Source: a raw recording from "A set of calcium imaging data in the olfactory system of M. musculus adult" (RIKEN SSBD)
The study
In vivo two-photon GCaMP imaging of sensory neuron cell bodies, their axon terminals in glomeruli, and mitral/tufted (M/T) cells, comparing activity during nasal airflow and during odors at several dilutions.

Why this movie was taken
It is one trial of a concentration series with octylamine, 'Pna' (probably phenethylamine) and no-odor blanks, collected to compare odors and dilutions. Here the odor is octylamine 1:100 (inferred from the label 'Oca100'). The mouse is living and tracheotomized, with artificial sniffing, one cycle per 0.6 s (inferred). M/T cells, inferred to be dendrites in glomeruli, express GCaMP3 (brighter when calcium rises). Both panels show the same 509 x 24 µm strip, 0.66 µm per pixel, enlarged 3x. Top: gray fluorescence, fixed contrast, gamma 0.8, lightly smoothed. Bottom: dF/F against the mean of 48-53 s, 4 µm blur: black no change, red +30%, yellow +80%, white +150% or more, blue -25%, cyan -50%. 207 frames, 0.106 s apart, each the mean of 3 scans, cover 48.0-69.8 s of a 73 s recording. Stimulus times are not recorded; odor onset at about 55 s is inferred from sampled trials. There is no breathing trace, no motion or bleaching correction, and detector offset is not subtracted.

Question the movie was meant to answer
Does calcium signal in the strip change around the inferred odor time, and if so where, when, in which direction and for how long?

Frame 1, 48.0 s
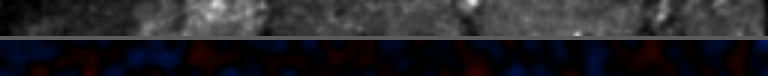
The strip crosses the surface of a living mouse's olfactory bulb, where mitral and tufted cells probably spread their dendritic tufts inside glomeruli. In the mouse, sensory neurons that express the same odorant receptor send their axons to the same few glomeruli and release glutamate onto these tufts. Periglomerular and short-axon cells restrain both sides, so an odor can excite one glomerulus and suppress its neighbour. GCaMP3 reports the calcium that enters as the dendrites depolarize and fire. Nasal airflow alone can also drive sensory neurons, in part mechanically, so artificial sniffing every 0.6 s probably supplies a rhythmic background input. The experiment asks how octylamine, an amine, changes that activity from about 55 s.

For now the dendrites appear to be at rest. Resting GCaMP3 fluorescence is uneven: one compact neuropil region is brightest, probably a strongly labelled tuft or one with higher resting calcium, and narrow dark gaps between paler regions may be vessels or glomerular borders. Calcium deviates only weakly, in small scattered rises and dips that do not follow these regions. This frame belongs to the reference period, so such patches are mostly noise, perhaps with some sniff-related activity; one frame cannot separate them.

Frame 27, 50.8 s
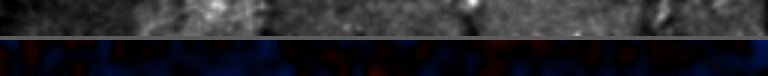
The dendrites are not silent at rest: those in the brightest neuropil already pulse with what is probably the artificial sniff. Calcium across the whole region rises and falls together by about 10% peak to trough, with crests near 48.1, 48.7, 49.4, 50.0 and 50.5 s, one every 0.6 s. The frame at 50.8 s catches it near the middle of one swing, so calcium looks close to reference by chance of timing.

The dim neuropil follows in step at about half the size, while the middle neuropil and far end barely move. Tufts in one glomerulus share sensory input and are thought to be coupled by gap junctions (PMC3459005), so an airflow-driven volley would lift them together. Mitral/tufted cells elsewhere also respond to clean-air inhalation (PMC6597857). GCaMP3 probably blunts each pulse. No breathing trace was recorded, but the same rhythm appears in a no-odor trial from this strip, and sideways movement at this rate is far below a micrometre. A depth shift cannot be fully excluded. An odor response must stand out against this rhythm.

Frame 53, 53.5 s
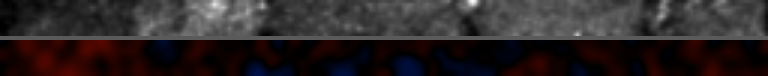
The dendrites in the brightest neuropil keep pulsing once per sniff period before the inferred odor time. Calcium crests at 51.2, 51.7, 52.3, 53.0 and 53.6 s and dips between, swinging about 10% peak to trough, largely within the region's borders. That regularity fits repeated airflow-driven input to one glomerular unit better than a passing spontaneous burst. From about 52.7 s the crests become lower and the troughs deeper, reaching 8-10% below reference at 53.3 s, so airflow drive is probably weakening slightly or being opposed by local inhibition.

Neighbouring glomeruli share the rhythm unequally. The dim neuropil follows at about half the size and rises to about 6% at 53.5 s, exaggerated by its low baseline. The half of the middle neuropil nearer the far end drifts up by only a few percent, and the other half stays flat. Glomeruli therefore differ in how strongly airflow alone drives them, through different receptors or local inhibition. None of this is yet an odor response.

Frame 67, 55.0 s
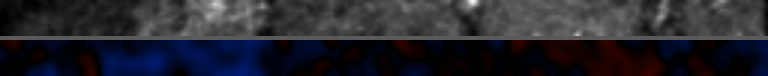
The dendrites of the brightest neuropil are sliding below their resting calcium level just before the inferred odor time, still pulsing with the sniff period. Troughs come at 53.3, 53.9 and 54.5 s, 0.6 s apart, and deepen to about 10-12% below reference; the crests between them now only just regain reference, and calcium is falling again at 55.0 s. The deepest trough stops close to the region's borders, as expected of tufts sharing one glomerular input.

A likely reading is weaker airflow-driven excitation, or more periglomerular inhibition, in each cycle. The rapid recoveries are part of the sniff rhythm, so they need no tissue movement, although the far end also dims faintly, by about 4%, at 54.5 s.

The dim neighbour crests near 6% at 53.5 and 54.1 s and then stays close to reference, and the middle neuropil only flickers. No sustained odor response has appeared.

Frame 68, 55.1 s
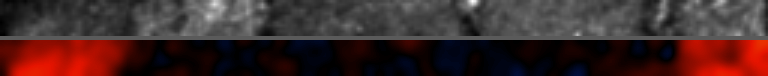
Mitral/tufted dendrites at two separate sites have abruptly taken up calcium, probably the first volley of octylamine-driven input. Between 55.0 and 55.1 s GCaMP3 signal climbs from just below reference to roughly 20-30% above it, both in the dim neuropil beside the brightest region and at the strip's far end. Raw fluorescence brightens at both sites too, so this is not just noise magnified by a dim baseline. Each rise largely stops at a neuropil border, as expected if two glomeruli receive axons from receptors that respond to this amine.

The brightest neuropil merely swings back to reference on its sniff rhythm and the broad middle neuropil barely changes, so the input is selective rather than a general airflow surge. A no-odor trial of the same strip has no comparable rise at either site. Rises in step at sites so far apart fit odor arriving with one sniff. Visible structures hold their places, which makes sideways movement unlikely, but one frame cannot exclude a depth shift or show whether the response lasts.

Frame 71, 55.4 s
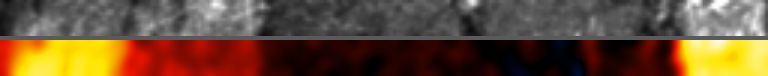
Octylamine input is now probably driving strong calcium entry into the mitral/tufted tufts at the two early sites, while a third group joins late. GCaMP3 signal climbs from roughly 20-30% above reference at 55.1 s to about 80% in the dim neuropil and nearly 100% at the far end by 55.4 s, most of it in the first 0.2 s. The slowing may mean that the first odor-laden sniff's volley is waning, or that feedback inhibition and indicator kinetics are flattening the rise.

The brightest neuropil starts about 0.1-0.2 s later and more gently, reaching roughly 20%, well above its sniff rhythm. Its rise extends to the border with the middle neuropil and stops there, as expected of a separate glomerulus whose receptor binds octylamine more weakly. Spillover of excitation or scattered light from its neighbour could add to the slightly stronger near edge.

The middle neuropil stays near reference while structures hold position, making tissue movement a poor explanation. No clear suppression is visible yet.

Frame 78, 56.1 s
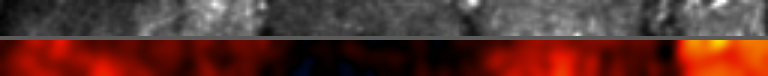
The early octylamine responders are already losing calcium while a new group of mitral/tufted tufts is recruited. In the dim neuropil, GCaMP3 signal falls from about 80% above reference to roughly 20% by 56.1 s, with a time constant near 0.4 s. This is fast enough that calcium entry has probably almost stopped, through a lull between sniffs, adapting receptors or GABA from periglomerular cells. The far end falls only to about 45%, with a small second crest at 56.0 s, so its input is probably stronger or outlasts its neighbours'. The brightest neuropil peaks later, near 30% at 55.6 s, then subsides.

The half of the middle neuropil nearer the far end switches on between 55.5 and 55.6 s, holds near 15-20%, and rises again at 56.1 s. Its other half, beyond a narrow dark gap, stays near reference, so the middle neuropil probably contains at least two glomeruli. The 0.4-0.5 s delay suggests weaker, later input. In a no-odor trial this same site also rises by 10-20% from about 55.5 s, so part of the early signal may reflect switched airflow rather than octylamine.

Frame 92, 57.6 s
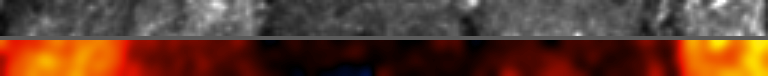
The octylamine responders now pulse once per sniff, on response envelopes that differ between glomeruli. At the far end, tufts crest at about 80% above reference at 56.6 s and near 60% at 57.1 and 57.6 s, falling between. In the dim neuropil the crests grow instead, from about 18% at 56.6 s to 28% at 57.2 s and over 50% by 57.6 s, with sharp borders and brighter raw fluorescence. Simple receptor adaptation therefore poorly explains the earlier decline there. Periglomerular inhibition that lifts is possible, but sensory glutamate itself can facilitate or adapt over successive inhalations (PMC8059884).

The brightest neuropil pulses in step with these two sites, cresting lower each time, about 20% and then 12-15%. Their common trough at 57.4 s is one of the regular 0.6 s cycles.

The late-recruited middle glomerulus fades from about 27% to 10%, and its crests at 56.3, 56.9 and 57.5 s fall in the others' troughs. Tissue movement fits this alternation poorly; a later sniff phase is more likely. A small patch in its neighbour stays faintly below reference, close to noise.

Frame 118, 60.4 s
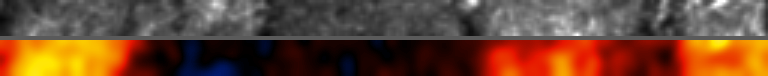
Octylamine responders strengthen sniff by sniff, several seconds after the inferred onset. In the dim neuropil, successive calcium crests 0.6 s apart rise from about 60% above reference at 57.7 s to 78, 90 and 97% by 59.5 s, then level off; at the far end they climb from 60% to about 90%. Between crests both sites lose some 25-35%, so the low values at 58.1 and 60.4 s are troughs rather than a waning response. Their shared timing suggests that each sniff renews sensory input to both glomeruli.

The late-recruited middle glomerulus builds too, from about 10% to 35-40%, strongest in a subset of its neuropil, and also by pulses. Its crests fall in the early sites' troughs, nearly half a cycle away, which suggests a later sniff phase through slower input or local inhibition. Movement cannot readily make neighbours alternate like this.

The brightest neuropil pulses in step with the early sites. Beside the dim neuropil it averages about 10% above reference, perhaps helped by scattered light; the rest has settled near reference, dipping slightly below it in troughs. Its excitation has largely faded.

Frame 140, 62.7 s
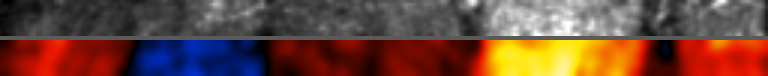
The odor-responsive glomeruli part ways: tufts in the two early responders lose calcium while the late-recruited middle glomerulus reaches its strongest response yet. The early sites keep pulsing at 60.7, 61.3 and 61.9 s; dim-neuropil crests stay near 95%, while those at the far end grow from 94% to almost 140%. Both then fall to about 20-30% by 62.7 s with a time constant near 0.5 s, as if excitation had largely stopped. The late glomerulus climbs from about 35% to over 80% as its response spreads to nearly all its neuropil.

The brightest neuropil swings from about 20% above reference at 62.0 s to 11% below at 62.7 s, with sharp borders and dimmer raw fluorescence. The other middle glomerulus, only a few percent up until now, jumps to about 24% at 62.0 s and is near 12% by 62.7 s.

Other trials of this strip, including a no-odor one, also change near 62 s, so stimulus flow probably ends then. In the no-odor trial the brightest neuropil rises instead, so the airflow switch alone does not explain its suppression. Lost excitation or inhibition could. The late glomerulus may be released from inhibition, but that is a guess.

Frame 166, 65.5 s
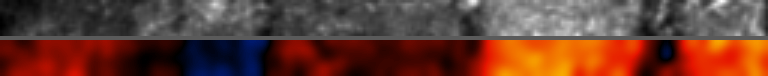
The mitral/tufted tufts have settled into a slower phase, probably the aftermath of the octylamine volleys. In the late-recruited glomerulus, calcium declines from about 80% to 50% above reference by 65.5 s, over several seconds, with small sniff-period ripples. The early responders, carrying the same indicator, had just lost their signal within about 0.5 s, so some calcium entry probably persists here through lingering odor, continued sensory input or prolonged tuft depolarization. Glutamate input in some glomeruli is known to return slowly after odor offset (PMC8059884).

Suppression in the brightest neuropil lasts across several sniffs, deepest near 16% below reference at 63.5 s, and each cycle lightens it briefly. The part beside the dim neuropil only touches reference at the crests of 64.9 and 65.5 s, falling about 10% low between; the rest stays low throughout. The step between the parts follows a faint dark seam, so this may be two glomeruli.

The dim neuropil ripples around 10%, while the far end rebuilds, its crests growing from about 30% to 42%. Renewed airflow drive could explain this. The late glomerulus crests when these two are low.

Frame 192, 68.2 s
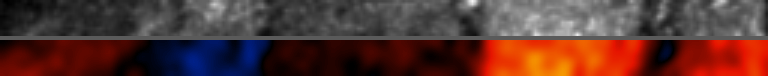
The mitral/tufted tufts show two superimposed processes: a slow odor aftermath and a shared rhythm at the 0.6 s sniff period. In the late-recruited glomerulus, calcium subsides from about 55% to 45% above reference by 68.2 s, averaged over the rhythm, consistent with persistent excitation waning slowly. A no-odor trial shows this glomerulus slightly below reference at the same stage, so drift is a poor explanation.

Tufts in the dim neuropil and far end crest together every 0.6 s, the dim site swinging between about 7% and 19%, the far end between about 21% and 45%. The brightest neuropil pulses with them, nearly in step. Common airflow input would explain this. The late glomerulus pulses too, by about 10%, but crests when the others are low; opposite swings across the strip fit depth movement poorly and suggest different sniff phases.

Suppression in the brightest neuropil lightens with each crest. The part beside the dim neuropil now averages close to reference, swinging from about 9% below to 7% above, while the rest remains low, about 8% on average. This is gradual recovery carried on the rhythm, and needs no off-response.

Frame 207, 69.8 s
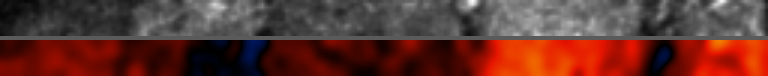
The mitral/tufted tufts keep pulsing with what is probably the sniff cycle, on top of an odor aftermath still present as the movie ends. Calcium in the dim neuropil and the far end crests together at 68.5, 69.1 and 69.6 s and falls between, swinging by roughly 10% in the dim neuropil and up to 20% at the far end.

The late-recruited glomerulus eases to about 40% above reference and swings between about 35% and 45%, cresting near 68.7 and 69.4 s when those two are low. It has done so consistently, so a different sniff phase is likely; slower input or lateral inhibition could set it. In the brightest neuropil, the part beside the dim neuropil now crests about 10% above reference, while the rest climbs only to reference at each crest and falls about 9% low between. Suppression is therefore almost gone from one part but not the other.

Nearly fifteen seconds after the inferred onset, the glomeruli still differ in level and timing. A no-odor trial ends with the dim and late sites at or below reference, so these remain odor-linked changes; the far end rises about 8% there, so a little of its signal may not be. Lingering odor and slow excitation cannot be separated.

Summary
Receptor-matched sensory axons excite mitral/tufted tufts in each glomerulus, while periglomerular and short-axon cells restrain them. From the start, tufts in the brightest neuropil, and weakly the dim one, pulsed every 0.6 s, the sniff period, probably driven by airflow. At 55.1 s calcium rose abruptly in the dim neuropil and at the far end, reaching about 80% and 100% above reference by 55.4 s. The brightest neuropil followed weakly, peaking near 30% at 55.6 s, as the late-recruited middle glomerulus switched on. The early responders dipped, then strengthened sniff by sniff, the far end reaching almost 140% at 61.9 s. Near 62 s, probably when odor ended, both collapsed to 20-30% within about 0.7 s, the late glomerulus passed 80%, the other middle glomerulus rose briefly to 24%, and the brightest neuropil fell, to 16% below reference at 63.5 s. Lost excitation or inhibition could explain that suppression. Afterwards the late glomerulus waned slowly to about 40%, while every site kept pulsing and suppression became shallower.

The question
Yes: calcium changes sharply near the inferred odor time, differently at each site. The 55.0 s frame shows only the sniff rhythm; 55.1 s shows the first odor rises. By 56.1 s the early sites and the late-recruited glomerulus are raised, while the other middle glomerulus stays near reference. The 62.7 s frame shows opposite directions, with strong excitation beside suppression. Strong excitation of the early sites lasts about 7 s, fluctuating; weaker excitation there and in the late glomerulus persists to 69.8 s, so its end is not seen. A no-odor trial of the same strip lacks the large early responses and the suppression near 62.7 s, but shows changes of 10-20% near 55.5 and 62 s, including at the late glomerulus, so small changes at those times may be switched airflow. Cause remains partly open: stimulus times, breathing trace, and motion and bleaching correction are missing, and each condition is one trial.

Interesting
1. The late-recruited glomerulus started about half a second after the early sites, peaked as they collapsed near 62.7 s, and declined over several seconds although the same indicator fell within 0.5 s elsewhere. Slowly growing sensory input, known in weakly driven glomeruli (PMC8059884), or release from inhibition could explain this. The timing is clear, the mechanism a guess. Timed odor across dilutions, imaging sensory terminals and M/T tufts, with local GABA receptor block, would test it.

2. The brightest neuropil reversed from weak excitation to suppression lasting seconds, with its two parts recovering unevenly. It may hold two glomeruli. I am fairly confident of the reversal, less of the split. Suppressed tufts elsewhere usually show reduced glutamate input (PMC8059884), so lost sensory drive is as plausible as lateral inhibition. Glutamate imaging with periglomerular silencing would separate them.

3. All responders pulsed every 0.6 s, but the late glomerulus crested while the early ones were low, both during and after the inferred odor. They probably follow different sniff phases. The alternation is clear; its origin is not, because airflow was not recorded. Recorded airflow, changed sniff rates and a calcium-insensitive reference fluorophore would test it.

